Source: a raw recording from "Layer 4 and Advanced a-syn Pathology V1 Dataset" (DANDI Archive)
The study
Alpha-synuclein preformed fibrils, which seed Lewy-like aggregates, were injected into mouse primary visual cortex (V1), and neuronal calcium was imaged there in vivo: in layer 4 at 3-6 months, and at an advanced stage in Thy1-jRGECO1a mice at 11-13 months. The files do not say which mice, if any, were controls.

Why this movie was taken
It is one of many runs collected to follow V1 activity. A live Thy1-jRGECO1a mouse, 13 months after injection, was imaged by two-photon during a run labelled DG (read as drifting gratings); stimulus times are not stored. jRGECO1a is a red calcium indicator in excitatory neurons; it brightens when they fire and does not label aggregates. Left: fluorescence, fixed contrast. Right: same field, dF/F above each pixel's 30th percentile in this clip, 0% (black) to +18% (white); fine speckle is noise and embossed edges are tissue motion. The clip covers 59.6 s of a 150 s run (10 Hz, 4 raw frames averaged, 0.4 s per frame), rigidly aligned and smoothed in time and space, so brief events are blurred. Bleaching is uncorrected. Scale not recorded; orientation uncertain.

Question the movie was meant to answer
What calcium activity, if any, do V1 excitatory neurons show during this visual stimulation run, where and when?

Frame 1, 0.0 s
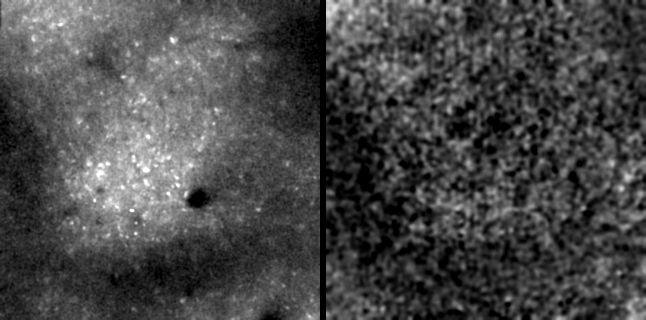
The tissue is the primary visual cortex of a living mouse, where excitatory neurons carrying jRGECO1a lie in a dense felt of dendrites and axons, the neuropil. When a neuron fires, voltage-gated channels admit calcium, the indicator binds it and brightens, then fades over roughly a second as pumps clear the calcium. In healthy V1, drifting gratings drive sparse subsets of cells tuned to orientation and direction, along with a shared neuropil signal from many fine processes. This run probes how much of that activity remains 13 months after injection; in other work, seeded alpha-synuclein aggregates disturb synapses and firing, but this animal's treatment is not stated.

At this moment no neuron stands out as active: the dF/F map holds only fine speckle and faint, broad unevenness, with no cell-shaped peak. Resting fluorescence is strongest in a central patch of neuropil studded with compact bright spots. Some may be small-looking somata, but others could be indicator stored in lysosomes, a known habit of jRGECO1a, or lipofuscin in an old brain, so brightness alone does not mean firing. The sharp round void beside the patch is probably a blood vessel in cross-section, and the broader dark bands probably lie beneath surface vessels that block light.

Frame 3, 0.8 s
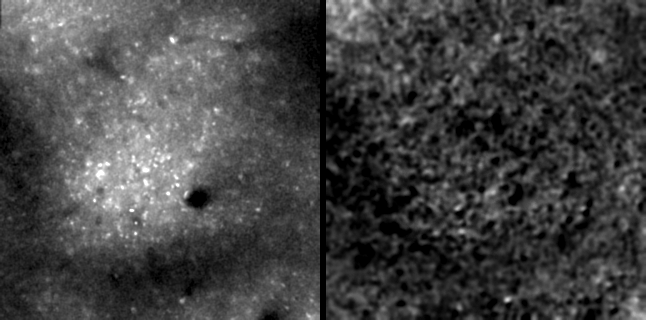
The excitatory neurons stay quiet at the level this recording can resolve. No cell body brightens clearly over these 0.8 s, and the neuropil shows no shared rise of the kind a strong grating response would be expected to produce. The dF/F map dims slightly overall, but its finer grain suggests a change in noise rather than calcium leaving the cells.

Small light-dark pairs sharpen around the bright spots and beside the vessel. They fit tissue shifting slightly, perhaps with pulse or breathing, better than firing, which should brighten a whole soma without a dark partner.

One faint, rounded patch far from the vessel, in dimmer neuropil, keeps its place throughout. It could be a soma with mildly raised calcium, but it is too weak to call. With stimulus times unknown, this quiet could be a blank period between gratings, sparse tuning or weakened responsiveness, and so cannot be attributed to pathology.

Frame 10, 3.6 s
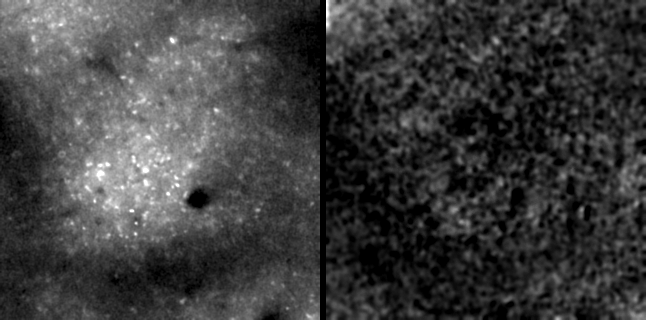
One small structure now offers a weak candidate for neuronal calcium activity, while the rest of the field stays quiet. In the neuropil at the edge of the bright-spotted patch, on the side away from the broad dark band, a compact, slightly elongated spot, already faintly raised at 0.8 s, strengthens to about 2.0-2.8 s, then fades almost into the speckle by 3.6 s. A weak burst of spikes in a small or partly out-of-focus soma, or calcium entering a dendrite, could produce this, with decay as calcium is pumped out. However, the fluorescence shows a small, Y-shaped bright structure resting there from the first frames, and the spot dims just as the tissue slips slightly sideways at 3.6 s. The rise is only modestly above noise, and temporal smoothing makes neighbouring frames look alike, so a resting process or punctum, made brighter and dimmer by tiny movements, is at least as likely.

The faint patch noted earlier in dimmer neuropil has sunk back into the speckle, weakening the case that it was an active soma. No neighbours join the new spot and the neuropil shows no shared rise, so nothing here indicates a broad grating response.

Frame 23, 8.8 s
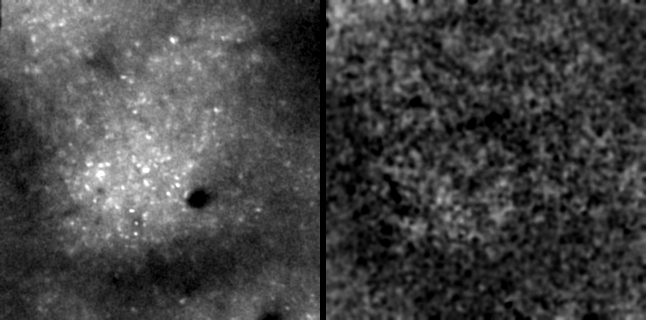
The small structure at the edge of the bright-spotted patch gives weak, fluctuating signals, while the rest of the excitatory population stays quiet. It is the same Y-shaped structure that brightened at 2.0-2.8 s: it is raised again at 4.4-5.2 s, blends into the speckle at 6.4 s, is clearest at 7.2-7.6 s, then weakens by 8.4-8.8 s without fully losing its light. Brief, low-rate firing in a small soma or a cluster of dendrites, a few spikes each time, could do this. However, some of the dips match small sideways slips of the tissue, its peaks are only modestly above noise, and a resting structure moving slightly within the plane would flicker the same way, so repeated firing is not established.

At 8.8 s the neuropil of the bright-spotted patch brightens diffusely. Shared synaptic and dendritic activity could do this, but the tissue also shifts and looks softer in this frame, so movement or a change of focal depth is at least as likely. A real neuropil response should persist once the tissue settles. Nothing yet ties either signal to a grating.

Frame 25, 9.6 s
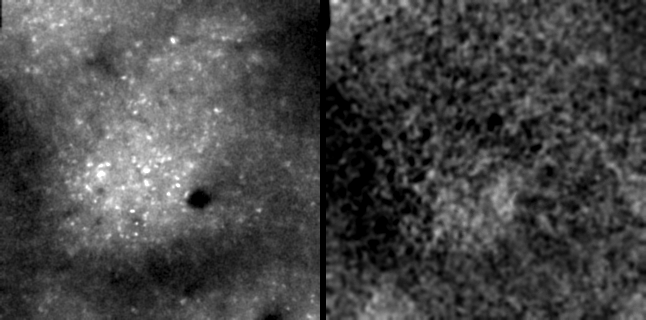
The neuropil of the bright-spotted patch keeps brightening, but the pattern now favours the brain moving over a purely neuronal response. From 8.8 to 9.6 s, the rise gathers into a smooth, broad zone that is strongest beside the round vessel, while the tissue flanking the patch on the side away from the vessel falls to the floor of the dF/F map. A second raised area appears across the broad dark band. Calcium entering many active dendrites and axons could brighten the patch, but would not readily explain such a fast, coherent loss elsewhere. A tilt or change of depth, or a shift of the shadow under surface vessels, could produce both; the newly exposed alignment border shows the field has moved. Locomotion or a change in posture is a possible cause.

The rise has persisted, but the tissue has not settled, so the test proposed at 8.8 s is still open. No individual soma stands out within the raised zone.

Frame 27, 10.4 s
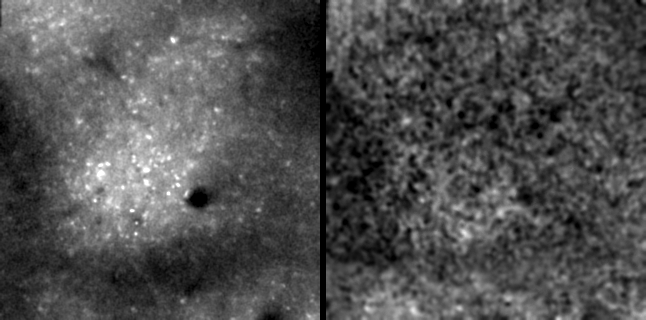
The brightening spreads over most of the field by 10.4 s instead of settling, yet its pattern still favours a moving brain over a shared neuronal response. The bright-spotted patch peaks near 10.0 s, about 4% above its level at 8.0 s, and has barely begun to fall at 10.4 s, although its smooth zone breaks into coarse grain. Meanwhile the neuropil across the broad dark band climbs to nearly a tenth above its level at 8.0 s, and the darkened flank recovers. Calcium entering many dendrites and axons could lift the patch, where the resting puncta barely brighten, so a local contribution stays possible. It would not readily make the dark band brighten most, or restore the flank at the same time; a changing tilt, depth or surface-vessel shadow would account for both. A bright rim with a dark partner forms beside the vessel, and the bright fleck at the patch's lower edge lies among sharp puncta, where a small shift could create it.

The Y-shaped structure at the patch's far edge also strengthens again by 10.4 s. It could be firing, but a resting structure coming into better focus is as likely; a decay in place once the tissue is still would favour firing.

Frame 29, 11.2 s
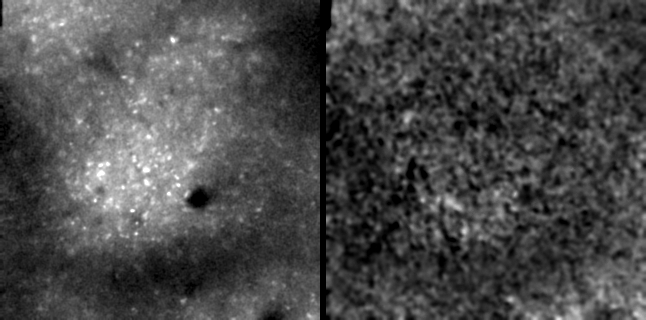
The brain is still moving, and this masks any clear neuronal response. By 11.2 s sharp dark gaps open along the flank and lower part of the bright-spotted patch, next to a new elongated bright streak. Firing neurons would add light to somata and dendrites but would not create these dark partners; displaced puncta and a change in depth would.

The brightening of the broad dark band is also sliding along it: it began at the end farthest from the vessels at 9.6 s, filled the middle at 10.4 s, and by 11.2 s has left the middle and is growing only at the opposite end. A wave of neuropil calcium could travel, but no soma lights up in its path, and a tilt or a shifting surface-vessel shadow that follows the band is the simpler explanation. The fleck at the patch's lower edge peaks at 10.8 s and then weakens, but lying among these distortions it is not good evidence of a calcium transient.

The Y-shaped structure beyond the patch stays raised through 11.2 s without a clear decay. Sustained firing could hold its calcium up, but so could a bright structure kept in focus by the shift, so its test remains open.

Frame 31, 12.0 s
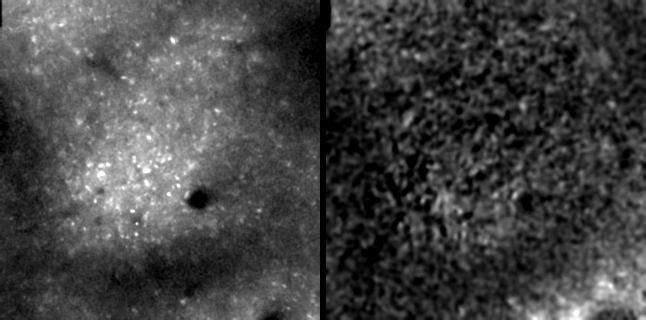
The brightening finishes its slide along the broad dark band and concentrates around a second dark void, probably another vessel, from 11.2 to 12.0 s, while much of the remaining field dims. Calcium entering many local dendrites and axons could raise such a zone. However, the smooth rise lacks soma-shaped peaks, and the small resting puncta inside it sharpen and brighten too, by more than the neuropil around them. Puncta of jRGECO1a in lysosomes respond poorly to calcium in other work (PMC4846379), so a better-focused or less shadowed zone fits better than firing. The round vessel supports continued movement: it gains a bright rim on one side and a dark partner on the other, as a sideways shift would produce. A local neuronal contribution cannot be excluded, but would be more convincing if the rise outlasted the movement.

In the bright-spotted patch, the streak breaks up and weakens, so it was probably displaced structure rather than an active dendrite. The Y-shaped structure beyond the patch dims slightly but remains visible; slow calcium clearance is possible, but with the brain still moving, this is not the clean decay needed to call it firing.

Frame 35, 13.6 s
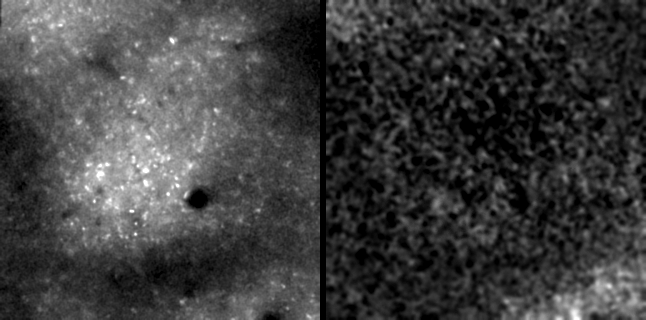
The brain is settling from its sideways shift, and the sharp distortions go with it, leaving no clearly firing neuron. Between 12.0 and 13.6 s the dark gaps in the bright-spotted patch fill in, the vessel loses its bright rim, and the alignment border recedes.

The compact spot beyond the patch brightens again at 12.4-12.8 s, now beside a dark partner, then fades by 13.2 s and is nearly lost at 13.6 s. Calcium clearance could be this fast, but the partner and the timing favour a displaced or refocused structure, so the spot fails as evidence of firing. A faint ring low in the patch at 12.8-13.2 s resembles a soma with an indicator-free nucleus, but it dissolves into speckle.

The neuropil across the broad dark band dims yet stays raised as the shift subsides, so local activity remains possible. However, the opposite corner of the field is also raised while the middle darkens, which better fits a lingering tilt or depth change.

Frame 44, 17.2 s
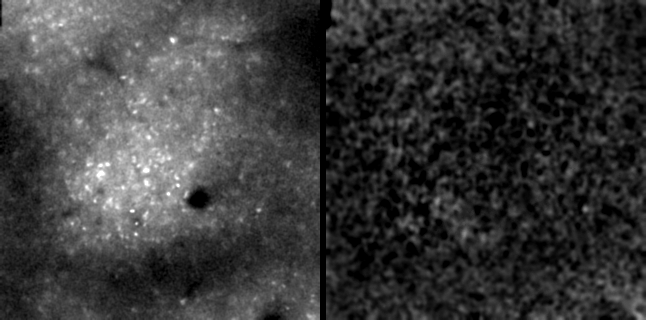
The neuropil across the broad dark band returns almost to baseline as the brain finishes settling, and the excitatory neurons again look quiet. Its raised signal falls steadily from 13.6 to about 16.0 s, outlasting the sharp distortions by a couple of seconds, so the test set at 12.0 s is partly met. However, the raised opposite corner fades over the same period while the darkened middle fills in, which better fits a slow relaxation of tilt or depth, or a vessel shadow changing as vessels adjust after movement. Fading local firing remains possible. A fleck beside the second void dims with its surroundings, so it adds no independent evidence of a cell firing.

By 16.8-17.2 s the alignment border reappears, indicating a small new shift. A pinpoint rise beyond the round vessel coincides with a resting bright punctum, so displacement or focus explains it more easily than a spiking soma. Faint patches persist in the bright-spotted neuropil, but none makes a clear transient.

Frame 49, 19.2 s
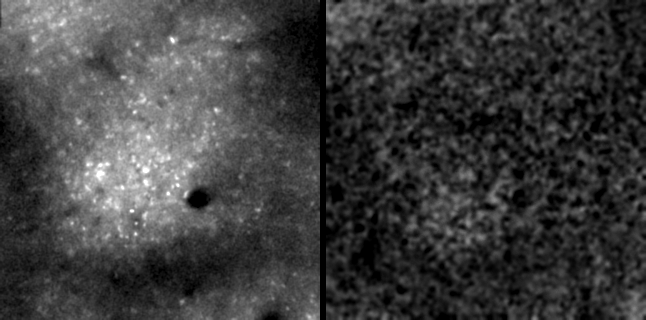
The neuropil of the bright-spotted patch brightens weakly and gradually, without any single excitatory neuron standing out. From about 18.0 to 19.2 s, scattered faint patches merge into a broad rise of about 2% beside the round vessel. Calcium entering many dendrites and axons at once, from locally shared synaptic input, could produce this.

However, the rise resembles a milder version of the 8.8-9.6 s episode: the lower flank of the patch, away from the vessel, darkens by 18.8-19.2 s, and the far corner beyond the patch brightens from about 18.0 s. By 19.2 s a bright streak also lies on the patch side of the round vessel, with a dark area on its other side. A small tilt or depth change therefore remains the likelier cause, though the sharp distortions of 11-12 s are absent, so a modest neuronal contribution is possible.

The pinpoint beyond the vessel fades by 18.0 s with no soma-like transient.

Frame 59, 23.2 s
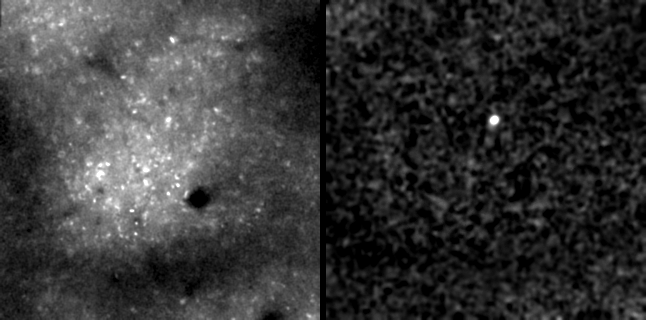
A single compact structure switches on in otherwise quiet tissue and becomes the strongest candidate for neuronal activity so far. In the neuropil beyond the bright-spotted patch, away from the broad dark band, a spot is absent at 21.2 s, appears by 22.0 s, and by 22.8-23.2 s shines about 45% above its earlier level, beyond the top of the dF/F scale. In the fluorescence it is newly visible beside a fainter resting punctum. It stays in place without a matching dark partner, while neighbouring puncta and the vessel barely change, so a shift or refocusing of the whole tissue is unlikely.

A burst of spikes opening calcium channels in a small soma, or in a dendrite in cross-section, could produce this. However, the spot is hardly wider than the resting puncta, and jRGECO1a in V1 neurons collects in lysosomes that are bright but respond poorly (PMC4846379). A single indicator-filled organelle carried into the plane is therefore also possible; a fall within about a second would favour spikes. The diffuse neuropil rise of the patch fades before or around this onset, and no neighbours join in. The link to a grating is unknown.

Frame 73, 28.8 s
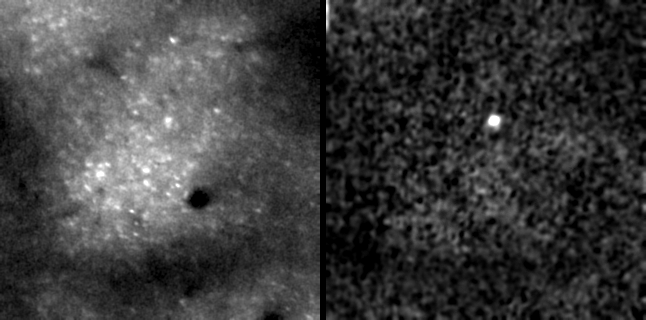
The spot beyond the bright-spotted patch holds its high signal for more than 6 s, far longer than a single burst of spikes would leave in this indicator. In Thy1-jRGECO1a mice the signal after a grating response halves in under 0.2 s (PMC6181368), yet this spot stays at the top of the dF/F scale from 23.2 to 28.8 s while nearby puncta hold steady for most of that time. Its clipped area widens somewhat by 26.8 s, and its fluorescence creeps up from about 45% to 49% above its earlier level. Sustained spiking, a prolonged calcium load in a stressed cell, or a bright organelle that has moved into the plane would each give a plateau, and only a clear decay could begin to separate them.

The neuropil of the bright-spotted patch brightens weakly by 28.0 s and more widely, past the vessel, by 28.8 s. Shared synaptic input could begin this, but at 28.8 s the tissue softens, the alignment border returns and the outer flank darkens, again favouring movement or a depth change. No second soma joins in.

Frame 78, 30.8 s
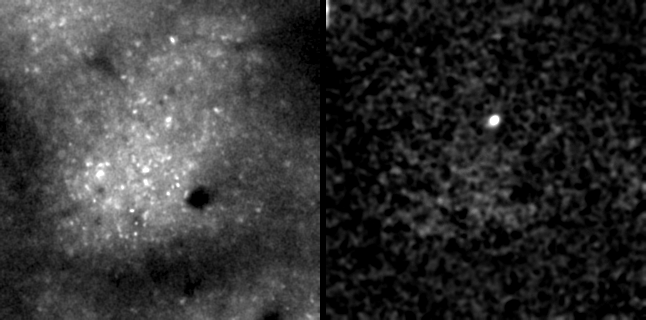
The neuron or process beyond the bright-spotted patch keeps its calcium signal high, now for more than 8 s, while the brain shifts around it and partly settles. Its spot stays at the top of the dF/F scale through 30.8 s. The clipped area narrows slightly from about 29.6 s, which could mean calcium starting to clear, but puncta across the field sharpen at the same time, so better focus could shrink it too. Staying bright through this focus change makes a brief focusing artefact less likely, though clipping hides modest changes. Sustained spiking and a stuck calcium load remain unseparated without a decay.

The neuropil rise around the patch and vessel is strongest near 29.2 s and fades to a weak remnant by 30.8 s. Calcium clearance could be this fast, but the fade accompanies refocusing and darkening at the vessel, favouring movement or depth change. No other soma lights up, so the only strong candidate remains a single cell or process.

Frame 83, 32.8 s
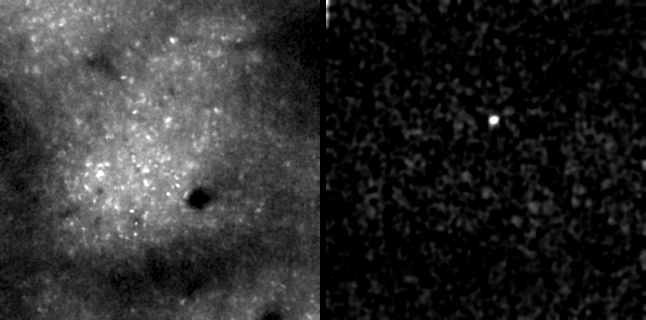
The structure beyond the bright-spotted patch is losing signal, but very slowly. Its spot still reaches the top of the dF/F scale more than 10 s after onset, yet the clipped core shrinks gradually from 30.8 to 32.4 s and stays small at 32.8 s, when its fluorescence is about 40% above its level before onset, against 49% at 28 s. Nearby puncta and the round vessel hold almost steady, so refocusing of the tissue explains this narrowing less well than it did near 29.6 s, and the loss remains when the darkening of the surrounding neuropil is taken into account. Tapering spiking or sluggish clearance of a calcium load could do this; so could an indicator-filled organelle sliding slowly out of the plane or bleaching.

The weak neuropil rise in the patch lingers to about 32.0 s, then sinks into speckle by 32.8 s. Fading shared input could do this, but the dimming extends across the field, so slow relaxation of depth or tilt is at least as likely. No other soma is clearly active yet.

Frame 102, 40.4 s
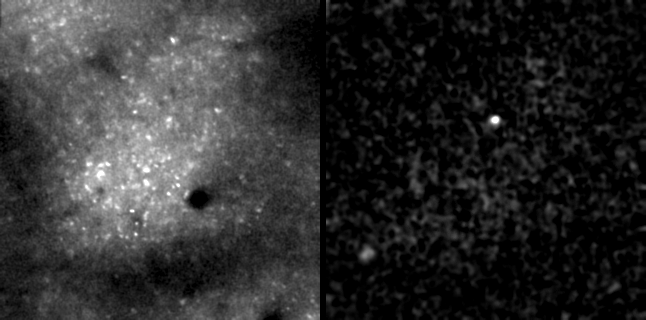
A second candidate for an active excitatory neuron joins the first, and both hold raised signals for seconds rather than firing in brief bursts. Beyond the bright-spotted patch, at the end of the broad dark band farthest from both vessels, a soma-sized patch two to three times as wide as the resting puncta becomes visible at about 33.2 s, reaches about 14% by 34.0 s and stays near that level through 40.4 s. Its soft outline suggests a soma slightly out of focus, perhaps kept loaded with calcium by repeated spikes. It has no dark partner, and it survives a small shift of the field at about 37-39 s, which argues against simple displacement. However, the tissue there is dim, so a small gain in light gives a large dF/F, and a slow focus change remains possible.

The first spot is still clipped 18 s after onset. It regains a little light at 36-39 s, then drops to about 36% by 40.4 s, its lowest since onset, so its slow loss continues unevenly. Spikes, a stuck calcium load and a bright organelle in the plane remain unresolved. The neuropil only flickers weakly, with no shared response.

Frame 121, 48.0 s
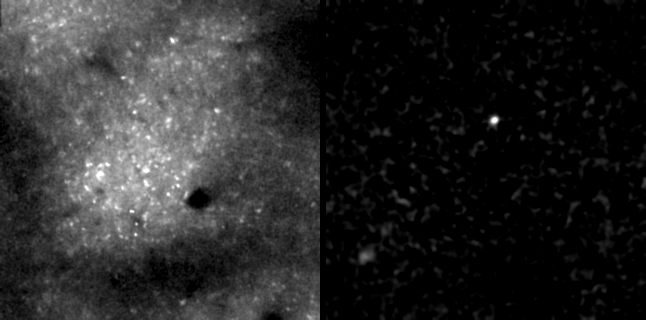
The first structure loses signal so slowly that a prolonged state, rather than a spike burst, now looks likely. Its spot stays clipped about 26 s after onset, but its true brightness has fallen by about a third, from 49% above its earlier level at 28 s to 29% near 45.6 s and 33% at 48.0 s. The loss remains after allowing for the darkening of the neuropil around it. Jerky, slow dimming could come from spiking that thins out, or from a calcium load that the pumps barely clear. In the fluorescence the spot is as compact as the resting puncta, so an indicator-filled lysosome that entered the plane and is drifting out or bleaching is a serious alternative.

The second, soma-sized patch also persists, about 15 s after appearing. It looks less defined by 48.0 s, yet relative to its surroundings it still stands 12-13% up, so most of its apparent fading is the general dimming rather than calcium clearing. The faint neuropil signal fades by 44.0 s, and no other cell becomes active. Signals this long do not resemble brief grating responses.

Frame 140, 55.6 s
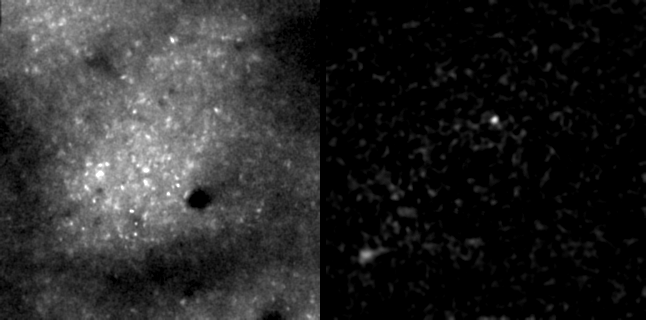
The first structure continues its slow loss and, about 33 s after onset, keeps only about half its peak signal. It recovers briefly to about 37% above its earlier level at 48.8 s, then falls to about 25% by 52.8 s and is again near 25% at 55.6 s. The surrounding map brightens from 54.4 s, so general dimming does not explain this. Slowing spikes with calcium pumped out could do so, but halving over more than 20 s is far slower than a normal transient. A bright organelle drifting out of the plane or bleaching fits equally well.

The second, soma-sized patch persists at about 15% above its surroundings more than 22 s after appearing, with no sign of clearance. Its short tapering extension at 55.6 s might be a proximal dendrite, but it is seen in one frame amid coarser speckle.

The map's darkening to 52-53 s and its recovery cannot be bleaching alone; slight focus change or shared neuropil input could contribute. No other soma becomes active.

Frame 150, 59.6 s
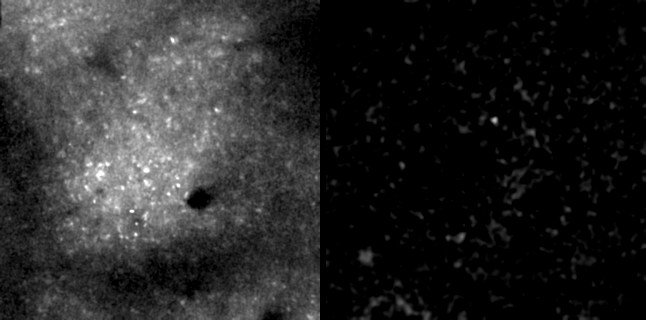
A third small structure gives a brief signal with a time course that neuronal firing could produce. In the neuropil a short distance from the first spot, on a punctum of what looks like a thin beaded process, a compact spot rises from about 58.0 s, peaks near 17% at 58.8 s and has lost nearly half of that by 59.6 s, though it is still visible when the clip ends. A few spikes, followed by calcium clearance, could produce this in a dendrite or axon. It has no clear dark partner, but it is modest, seen once, no larger than a resting punctum and broadened by smoothing, so it remains tentative.

The first spot has dimmed and shrunk unevenly, recovering at 57.6 s, and about 37 s after onset it keeps roughly 20% of extra light, less than half its peak; slow calcium loss and a punctum drifting out of focus remain unseparated. The second, soma-sized patch looks fainter at 59.6 s, but so does the neuropil around it, and relative to those surroundings it still stands about 14% up, so its signal has not cleared. Neuropil beyond the vessel and across the dark band rises faintly, suggesting another slight tilt. The tapering extension of the soma-sized patch does not persist, so the dendrite suggested at 55.6 s is unsupported.

The clip ends with sparse, uncertain activity and no clear population response to gratings.

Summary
In V1, excitatory neurons admit calcium when they spike; jRGECO1a brightens, then in Thy1 mice halves in under 0.2 s after a grating response (PMC6181368). Here most neurons showed no resolvable firing for the whole minute. Early flickers, clearest at 2.0-2.8 s and 7.2-7.6 s, came from one resting structure at the edge of the bright-spotted patch and partly followed small tissue slips. From 8.8 to about 16 s the brain shifted: brightening filled most of the field by 10.4-10.8 s and slid along the dark band from one end to the other, better explained by tilt, depth change or vessel shadow than by shared firing. Milder episodes came near 19 and 29 s.

One compact spot, no bigger than the resting puncta, switched on between 21.6 and 22.4 s, peaked near 49% above its earlier level at 25-28 s, then declined unevenly to about 20% by 59 s; the display's ceiling hid most of this fall. A soma-sized patch arose at about 33 s and was still about 14% above its surroundings at 59.6 s. A third spot rose and half faded at 58-59.6 s. The field dimmed by about 5% overall, so bleaching or slow drift affects comparisons across time.

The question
The movie answers this partly. Any excitatory activity was sparse: the compact spot (22.0 s onward; 32.8 s shows it isolated in a quiet field), the soma-sized patch (from about 33 s) and a brief, tentative event near 58.8 s. The first two last too long for ordinary transients and are not proven firing. The broad neuropil changes at 8.8-16 s are mostly movement. The quiet frame at 17.2 s shows no population response. Noise alone does not explain the quiet: most soma-sized transients of 20-30% would have been detectable here, and a run from the same mouse a month earlier shows dozens of such events, typically about 1 s long. That run may sample another field or depth. Without stimulus times, grating responses cannot be tested, and with no stated treatment, the quiet cannot be assigned to synuclein pathology.

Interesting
1. The compact spot stays bright for over 37 s while slowly losing more than half its signal. It could be sustained spiking that thins out, a poorly cleared calcium load, or an indicator-filled lysosome (a known jRGECO1a habit, PMC4846379) entering and leaving the plane. I am confident of the step and slow decline, but not of the cause. Volumetric imaging with a calcium-insensitive reference dye would separate focus from calcium.

2. The soma-sized patch stays raised for more than 26 s in dim tissue, possibly slow calcium handling or repeated firing. Slow changes lasting many seconds also appear in another run from this mouse at 13 months, so slow focus drift is a real rival. Confidence in firing is low. Targeted electrical recording, and repeated runs with the same cell in focus, would test it.

3. Neuropil brightening recurs with tissue shifts, and at 9.6-13.6 s it travels along the dark band, where resting puncta brighten too. Locomotion or arousal could move the brain, shift the shadows of surface vessels and raise neuropil calcium together. The movement is fairly sure; the vascular and neuronal parts are guesses, and the round vessel shows no clear change in size. Track running and pupil, label plasma, and compare with a static red fluorophore.

